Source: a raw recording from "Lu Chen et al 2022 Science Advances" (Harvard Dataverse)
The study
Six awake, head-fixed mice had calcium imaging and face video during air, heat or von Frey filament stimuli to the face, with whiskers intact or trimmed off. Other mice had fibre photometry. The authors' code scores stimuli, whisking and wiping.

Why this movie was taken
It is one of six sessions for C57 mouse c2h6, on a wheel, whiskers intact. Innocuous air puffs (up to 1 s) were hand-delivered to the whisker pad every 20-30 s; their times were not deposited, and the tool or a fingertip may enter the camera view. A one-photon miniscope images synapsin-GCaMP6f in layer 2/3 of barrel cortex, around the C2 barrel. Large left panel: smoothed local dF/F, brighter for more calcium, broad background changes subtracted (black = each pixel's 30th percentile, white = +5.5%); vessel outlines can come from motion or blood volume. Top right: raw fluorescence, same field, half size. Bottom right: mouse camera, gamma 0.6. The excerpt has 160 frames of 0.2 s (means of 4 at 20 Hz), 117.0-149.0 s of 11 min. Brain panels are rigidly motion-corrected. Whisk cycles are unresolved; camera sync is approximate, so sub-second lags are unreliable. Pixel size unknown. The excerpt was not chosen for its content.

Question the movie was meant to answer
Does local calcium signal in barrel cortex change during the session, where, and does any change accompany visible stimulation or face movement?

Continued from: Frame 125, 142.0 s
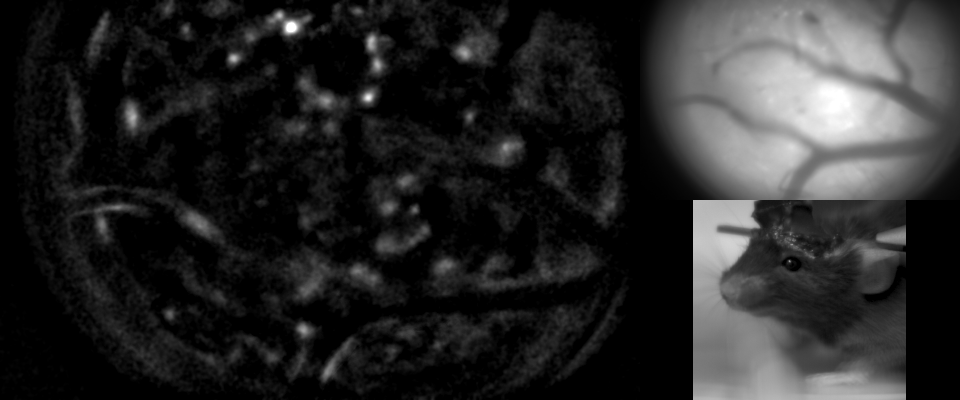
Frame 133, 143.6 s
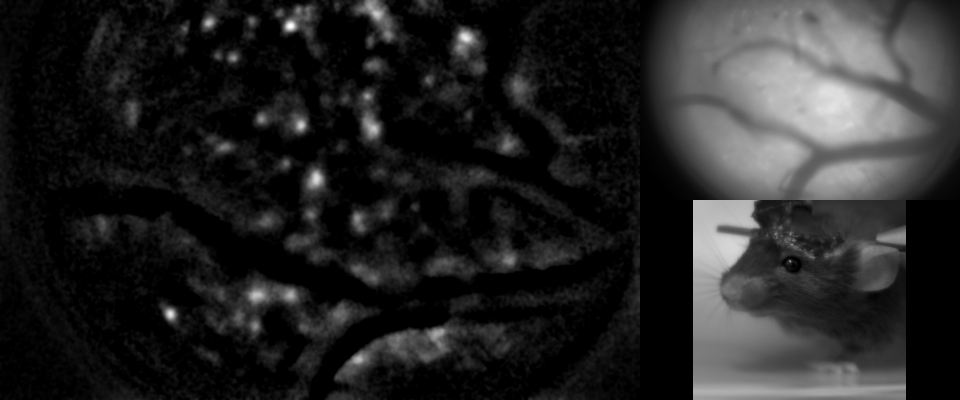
Layer 2/3 rebounds to a broad pattern after the dip that followed the facial reaction, and it does so with nothing visible near the face. Lit sources climb from about 28 at 142.2 s to about 38 at 142.6 s and 43 at 143.2 s. Between 142.2 and 142.6 s, several upper-edge neurons, a column of upper-central cells and two left-central cells brighten, while the ring right of centre breaks up. The tool tip has sunk out of view by 142.6 s and the eye stays open. A forepaw stays planted through this first wave, and the chest and forelimbs blur only from 142.8 s, so stepping did not start it. A delayed response to the pad contact, arousal lingering after the facial reaction or ongoing activity fits better, with locomotion able to sustain the later part.

The vessels turn dark over 142.6-143.0 s, probably through displacement or increased blood volume, so the abrupt first wave and the glow beneath the lower vessel are partly doubtful. Later rises are more convincing: with the vessels already dark, a central neuron climbs from faint at 143.0 s to bright at 143.6 s, and a second lower-left cell joins one already lit. The brightest upper-edge cell dims, consistent with calcium clearance.

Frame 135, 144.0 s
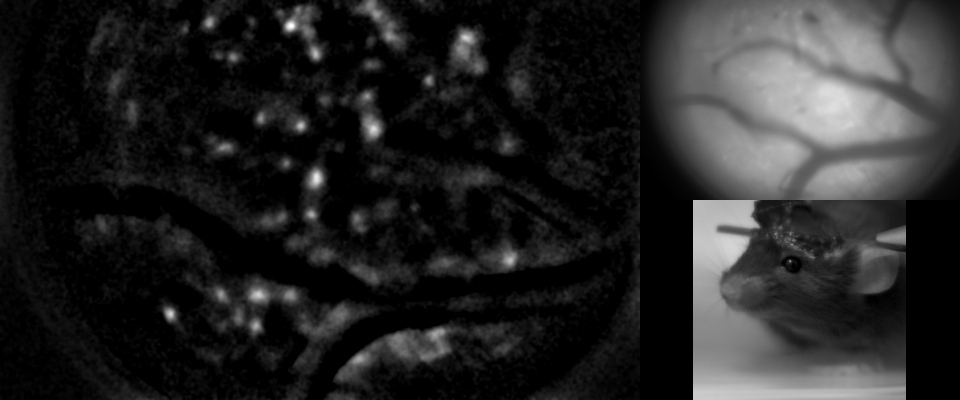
Layer 2/3 keeps its broad pattern and adds a few neurons while the mouse takes another step, so the recruitment that began around 142.2 s has not yet run down. Just below the bright upper-edge cell, a neighbour climbs from faint at 143.6 s to distinct at 144.0 s. A small cell left of the upper-right cluster rises over the same frames, as do a cell above the right-hand vessel and another member of the lower-left group. The central neuron stays bright, fitting continued firing or slow calcium clearance.

The main lower vessels stay dark throughout, so the gradual rises of these compact spots are probably spiking. The upper-right vessel's dark band weakens by 144.0 s, making the fading source beside it ambiguous.

The paw on the wheel blurs and almost disappears as the chest shifts, and the whiskers smear, probably from whisking. With the eye open and no object near the snout, locomotion, self-generated whisker movement or arousal remains the likelier drive, though an unseen puff cannot be excluded.

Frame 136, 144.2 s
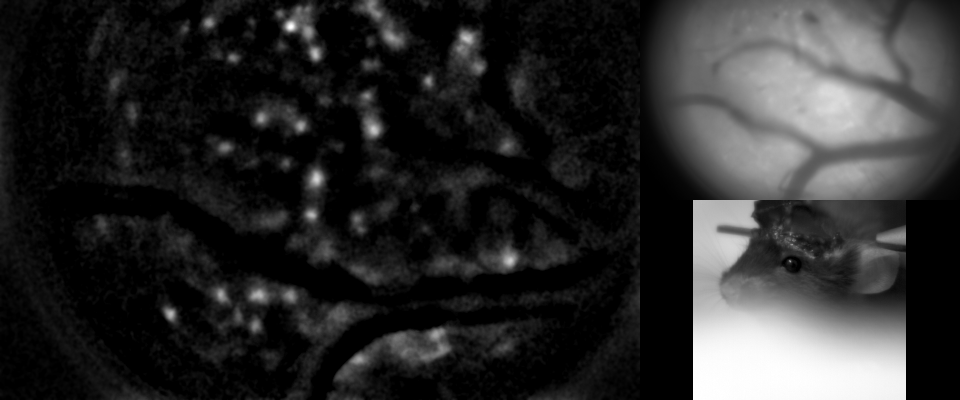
Layer 2/3 holds nearly the same set of active neurons as a large blurred object, probably the experimenter's hand close to the camera, comes in from below and veils the jaw and lower snout. The upper-edge, upper-right, upper-central and lower-left cells were all lit before it appeared, so this approach cannot have started their firing. Their brightness changes little over 0.2 s, which fits either continued spiking or calcium that has not yet cleared.

The upper-right vessel turns dark again and the main vessel bands deepen, while diffuse signal on the right and beneath the lower vessel weakens. Tissue shift or blood volume probably explains these changes, keeping that glow doubtful as spiking. The compact cells survive the same vessel change, which supports a neuronal source.

The eye stays wide open, so there is no defensive blink yet. The veil hides much of the whisker pad, so contact or a puff cannot be judged, and any calcium response to this approach could still be to come.

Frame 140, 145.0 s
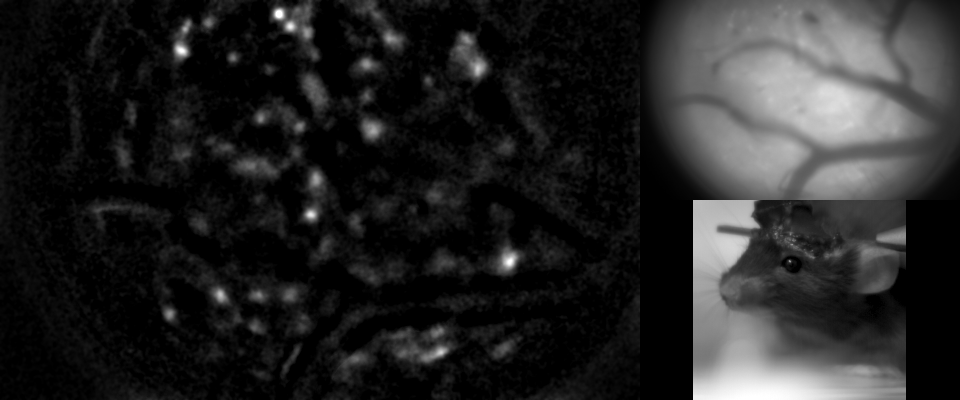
Layer 2/3 keeps about 40 lit sources but exchanges several of them as the experimenter's fingertip or tool sweeps over the whisker pad. A neighbour beside the bright upper-edge cell and an upper-left neuron, both inconspicuous at 144.2 s, become distinct by 144.6-144.8 s and bright by 145.0 s; the cell above the right-hand vessel also strengthens. The upper-left neuron is the one recruited around the blink at 131 s, so the same cell returns at a second close approach. The object overlaps the pad at 144.6 s, then drops below the chin, so the first rises are too close to its arrival to order. Whisker touch or air could contribute, as could locomotion or arousal, but the eye stays open and contact is unproven.

These rises begin while the vessels are still dark, favouring spiking. Meanwhile the left-central and several lower-left cells dim, probably clearing calcium. From 144.8 s the vessel bands weaken and a thin bright edge appears on the left, so displacement or blood-volume change may shape later changes, including the glow beneath the lower vessel separating into spots.

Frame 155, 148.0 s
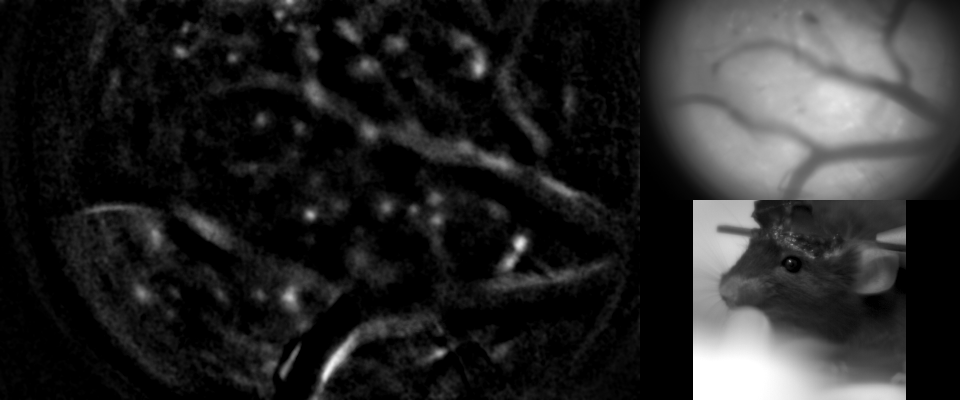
Layer 2/3 activity drains from the upper cortex while a few neurons farther down take over, and lit sources slip from about 37 to about 30. The upper-left, upper-edge and upper-central cells are still visible at 145.6 s but decline steadily from then on, consistent with slower firing and calcium clearance; the upper-right source outlasts most of them. Meanwhile a lower-left cell and a pair right of centre strengthen by 146.0 s and are bright at 146.4 s, as the vessel bands weaken and the fingertip or tool sits low, away from the snout. Spiking from ongoing activity, whisking or arousal therefore fits better than a new approach.

The cell above the right-hand vessel elongates at 146.4 s and resolves into two by 147.0 s, probably as a neighbour joins, although returning bands make some refocusing possible. A spot between the central cell and the pair also appears by 147.0 s, then fades.

The object rises to the chin by 148.0 s without a blink or broad recruitment. The lower-left glow, sharply bounded by vessel and arc, probably reflects displacement or blood volume.

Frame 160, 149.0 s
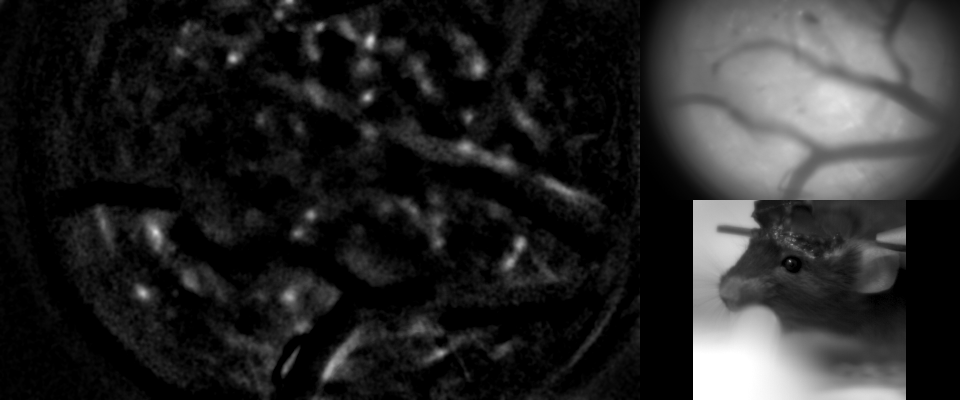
Layer 2/3 firing returns to the upper cortex just after the fingertip or tool passes over the lower snout. The object rises from the chin at 148.2 s, covers the mouth and lower snout by 148.4 s, then eases back below the chin. Several compact upper-central spots, which had been dark for seconds, strengthen from about 148.4-148.6 s and are clear by 148.8-149.0 s, with an upper-left cell joining. This order suits a response to whisker touch or air, but the eye stays open, contact is unproven, and whisking or ongoing activity could do the same. The total stays near 30 lit sources, so this is a local return rather than broad recruitment.

The lower vessel bands and left-hand arc flip from bright to dark at 148.6-148.8 s, so displacement or blood volume may contribute. That reversal supports my doubt about the lower-left glow, whereas the compact cells inside it persist and look neuronal. The pair above the right-hand vessel dims, consistent with calcium clearance.

Across this excerpt, small neuronal groups turn over repeatedly, with or without visible approaches, on top of a slow rise and partial fall in how many are active. Of the three eye closures, near 121, 131 and 141 s, only the one at 131 s is followed by a clear net gain of active neurons.

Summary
Layer 2/3 neurons in barrel cortex receive whisker touch through brainstem, thalamus and layer 4, and running with whisking raises their activity even without touch (known from other work [PMC6565743]). GCaMP6f reports their spiking through calcium that clears slowly. Here the mouse walked for most of the excerpt while small groups of neurons replaced one another, and some cells returned: two lit at 118-121 s fired again from 125.5 s. Beneath this turnover, the number of lit sources rose from about 15-20 up to 127 s, to about 27 at 127.5-131 s and 40-45 by 133-138 s, then fell to about 30 by 148 s. The two steepest early rises came at 127.1-127.5 s, as the hand entered, and at 131.1-132.3 s, around an eye closure. A tight upper-edge group built up from 135.5 s. After the eye closures at 140.7 and 141.5 s activity dipped, then rebounded from 142.2 s with the face clear, before stepping resumed. Vessel bands repeatedly switched sign through displacement or blood volume, so compact cells that survived those switches are most convincing.

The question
The movie answers partly. Local calcium signal clearly changes: compact cells across the upper, central and lower-left cortex brighten and fade over seconds, and roughly twice as many are active at 133-145 s as at the start. Whole-field brightness does not explain this, since equally bright moments near 118 and 144 s hold about 16 and 40 sources. Whether stimulation causes it is unresolved. The eye closed three times with an object nearly still at the face: near 121 s with a flinch, 131.3 s and 140.7 s. Only the one at 131 s was followed by a clear net gain; at 121 s the number was unchanged, and at 140.7 s as many cells dimmed as brightened. Puffs came every 20-30 s, so the 121 and 141 s events fit the schedule better than 131 s, which weakens a simple puff response. Cells also rose without a visible approach at 117.6 s. In the same mouse with whiskers trimmed, up to about 30 sources still lit up, and the number fell from about 25 to 11 during a 5 s rest, so whisker touch is not required and behavioural state probably contributes. Puffs are invisible, whisking is unresolved, and sub-second order is unreliable.

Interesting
1. Active neurons accumulate over about 15 s and stay numerous for another 10 s, outlasting any one approach. Repeated handling may raise arousal, or sustained running and touch may hold layer 2/3 active. The rise is fairly secure, its cause a guess. Pupil and wheel-speed recording, with sham approaches, could separate these.

2. The upper-edge neurons brighten together from 135.5 to 138 s and several stay lit past 143 s. They may form an assembly with shared input. The clustering is fairly secure, but shared input is a guess. Correlations across the full session, then cellular-resolution two-photon imaging with single-whisker deflection, could test it.

3. Facial reaction and cortical recruitment come apart: the strongest flinch, at 121 s, adds no neurons, while the blink at 131 s does. Brain state may gate the response, or the 131 s gain may be part of the slow rise. Confidence is low with three events. Logged puffs repeated many times in rest and running, with high-speed whisker video, could test this.

